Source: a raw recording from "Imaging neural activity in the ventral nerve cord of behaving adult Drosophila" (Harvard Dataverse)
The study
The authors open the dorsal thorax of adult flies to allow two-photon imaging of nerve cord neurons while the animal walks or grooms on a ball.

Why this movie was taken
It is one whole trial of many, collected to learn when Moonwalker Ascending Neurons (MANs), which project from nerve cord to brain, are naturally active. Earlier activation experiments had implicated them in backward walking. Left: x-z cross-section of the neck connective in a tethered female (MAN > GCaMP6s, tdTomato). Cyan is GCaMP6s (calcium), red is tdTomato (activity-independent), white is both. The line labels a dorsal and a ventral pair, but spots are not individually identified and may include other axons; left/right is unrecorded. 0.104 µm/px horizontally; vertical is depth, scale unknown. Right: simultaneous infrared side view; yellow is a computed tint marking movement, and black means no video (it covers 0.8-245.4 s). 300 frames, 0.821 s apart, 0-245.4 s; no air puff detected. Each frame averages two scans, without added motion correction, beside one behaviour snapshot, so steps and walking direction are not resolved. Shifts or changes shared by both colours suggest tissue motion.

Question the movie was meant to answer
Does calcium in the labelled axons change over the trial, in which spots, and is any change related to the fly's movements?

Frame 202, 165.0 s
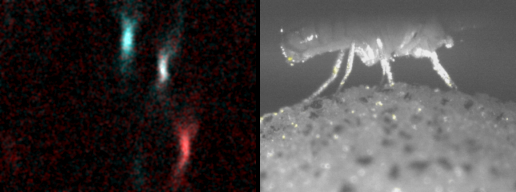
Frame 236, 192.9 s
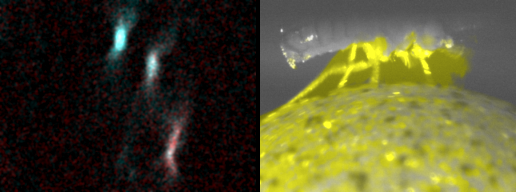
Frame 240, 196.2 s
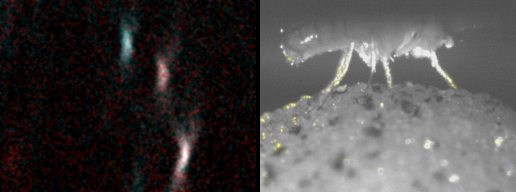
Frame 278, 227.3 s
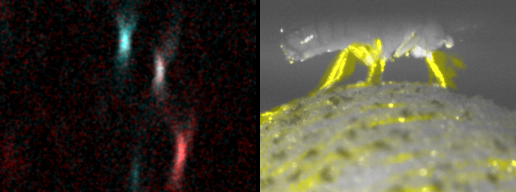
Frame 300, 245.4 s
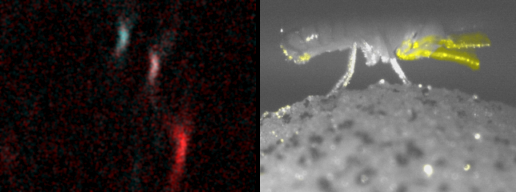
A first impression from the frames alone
Two bouts seconds apart recruit different axons. Seen: in the 207.7-209.4 s bout the deepest axon roughly triples its GCaMP6s/tdTomato ratio while the upper pair stays near its floor. In the 213.5-215.8 s bout the pair triples and the deepest hardly changes. All profiles were quiet before the first bout, so carry-over cannot explain it. Established: tissue motion shared by both fluorophores does not raise the ratio in selected axons. Inference: the line contains at least two ascending channels reporting different actions, so averaging all labelled axons would hide this.

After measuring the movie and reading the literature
Deep and upper neck axons sometimes fire separately
In one fly, a deep labelled neck axon brightened without the upper two in 6 of 53 walking bouts and the upper two brightened without it in 1, while the upper two never separated from each other; why this happens is untested.

What cannot be answered comes first. Linking each axon to an action needs signed ball rotation and leg tracking, and naming it needs a traced cell body; this file has neither. A test that could be run went against my own earlier reading. The deep axon is not a better walking reporter than the upper pair: it responded in 67 of 68 bouts but the pair did in 62, the deep count did not beat circular shifts in any movie, and walking explains more of the pair than of the deep axon in three of four movies.

What is seen is narrower and solid. In the first brief run (frames 254-256) the deep axon's calcium ratio rises from 0.16 to 0.57 while the upper pair stays near its floor. In the second (261-264) the pair rises three- to fourfold and the deep axon barely moves, 0.19 to 0.25. Fixed boxes agree, and deep tdTomato stays flat. The pair did rise slightly just after the first run, so that bout fails a stricter limit; the second passes all five settings.

Across three trials of this fly, 6 of 53 bouts are deep-only and 1 is pair-only, with the silent axon quiet beforehand. The same rule never separates the upper axons from each other, which is the control that matters. The spread is uneven: 2 of 20 bouts here, 0 of 17 at 18:05, 4 of 16 at 17:57, where one walk lasts 11 seconds with a flat pair. A second fly gives 0 of 15 by this rule; its one candidate began with the pair already high. With walking regressed out, deep and pair correlate at only 0.07-0.22 in all four movies, against 0.83-0.98 within the pair, though fly 4 moves a great deal.

Could processing have made this? Averaging two scans can blur or double a profile, but both copies keep its colour (inference); fixed contrast and gamma were inverted where values were not clipped. No motion correction exists in the file, yet results hold with and without tracking. Frames 0.8 s apart limit timing: deep before pair held at 17:57, marginally here, not in the other two. The two bouts were picked as a striking excerpt, which is why whole-trial counts are given.

The nearest paper opened, the dataset's own, analyses the dorsal pair, links it to pushing and reports left-right correlation 0.96. The survey opened gives MANs as pushing and backward walking. Neither, in passages read, shows ventral axons. What is left as new is the deep axon's partly separate signal in one fly. Refractoriness, turn selectivity and an off-target axon remain open.

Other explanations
1) Tissue motion, focus shift or bleed-through (<3%). For: tissue moves several pixels in bouts. Against: deep red is flat while green nearly triples; opposite effects in the two bouts; fixed boxes agree.
2) One shared signal with different gain, threshold or delay (~8% as the full account). For: most bouts recruit both, bout 1 was only 2.5 s, and the pair rose slightly after it. Against: the 11 s deep-only walk, bout 2, and in fly 2 bouts where both were quiet beforehand (n = 38) pair and deep rises are not correlated (rho 0.19, p=0.25) while top and mid are (rho 0.93).
3) Deep axon refractory after bout 1 (~12%, contributor to bout 2). For: the bouts are 4 frames apart; fly 2 trend with rest gap rho 0.27, p=0.053. Against: fly 4 rho -0.19; deep responded after gaps of 2-3 frames in bouts 64 and 115.
4) Deep selective for turn direction or body side (~25%, not excluded). Blur-based proxies separated nothing consistently, but had no positive control, so this is untested rather than negative.
5) Deep is an off-target or descending axon (~30%). No cell body or morphology is visible.

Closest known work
Nearest, PMC6197219 (opened, by search terms): the dataset's own paper. Same: locked pair (0.96; here 0.97) and a ventral pair known to be labelled. Differs: no ventral analysis found. Left as new: the deep axon's activity and its separation from the pair in 7 of 53 bouts of fly 2.
PMC10076225 (opened, by search terms): survey including the MAN split line. Same: MANs encode pushing and backward walking, forward walking more weakly; different ascending neurons encode different behaviours. Differs: no passage found separating dorsal from ventral MANs.
PMC10168698 (abstract only): walking-related brain activity with cell-specific responses; not MANs.
PMC7710706 (abstract only): MDN targets and backward walking; not MAN activity.
The original MAN activation paper (ref. 25 of PMC6197219) was not opened.

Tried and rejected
- My earlier reading, deep = walking in general and pair = something else: rejected (numbers under best explanation).
- My earlier count of seven deep-only bouts in two flies: narrowed to six in one fly. The fly 4 bout (189-200) began with the pair already high (0.76 of range), so it could not show a fresh rise.
- Fly 4 pair-only rises came from a looser frame criterion and do not count as bouts at the main threshold.
- Ball blur as a stand-in for turning or pushing: nothing consistent in three fly 2 movies, fly 4 output cut off, no positive control.
- Foreleg grooming as the deep trigger: deep rise near zero or negative in three movies; 0.033 in 17:57 on only 4 frames.
- Refractory deep axon: weak trend in fly 2, absent in fly 4.
- Faint fourth profile: almost no red, so no reliable ratio.

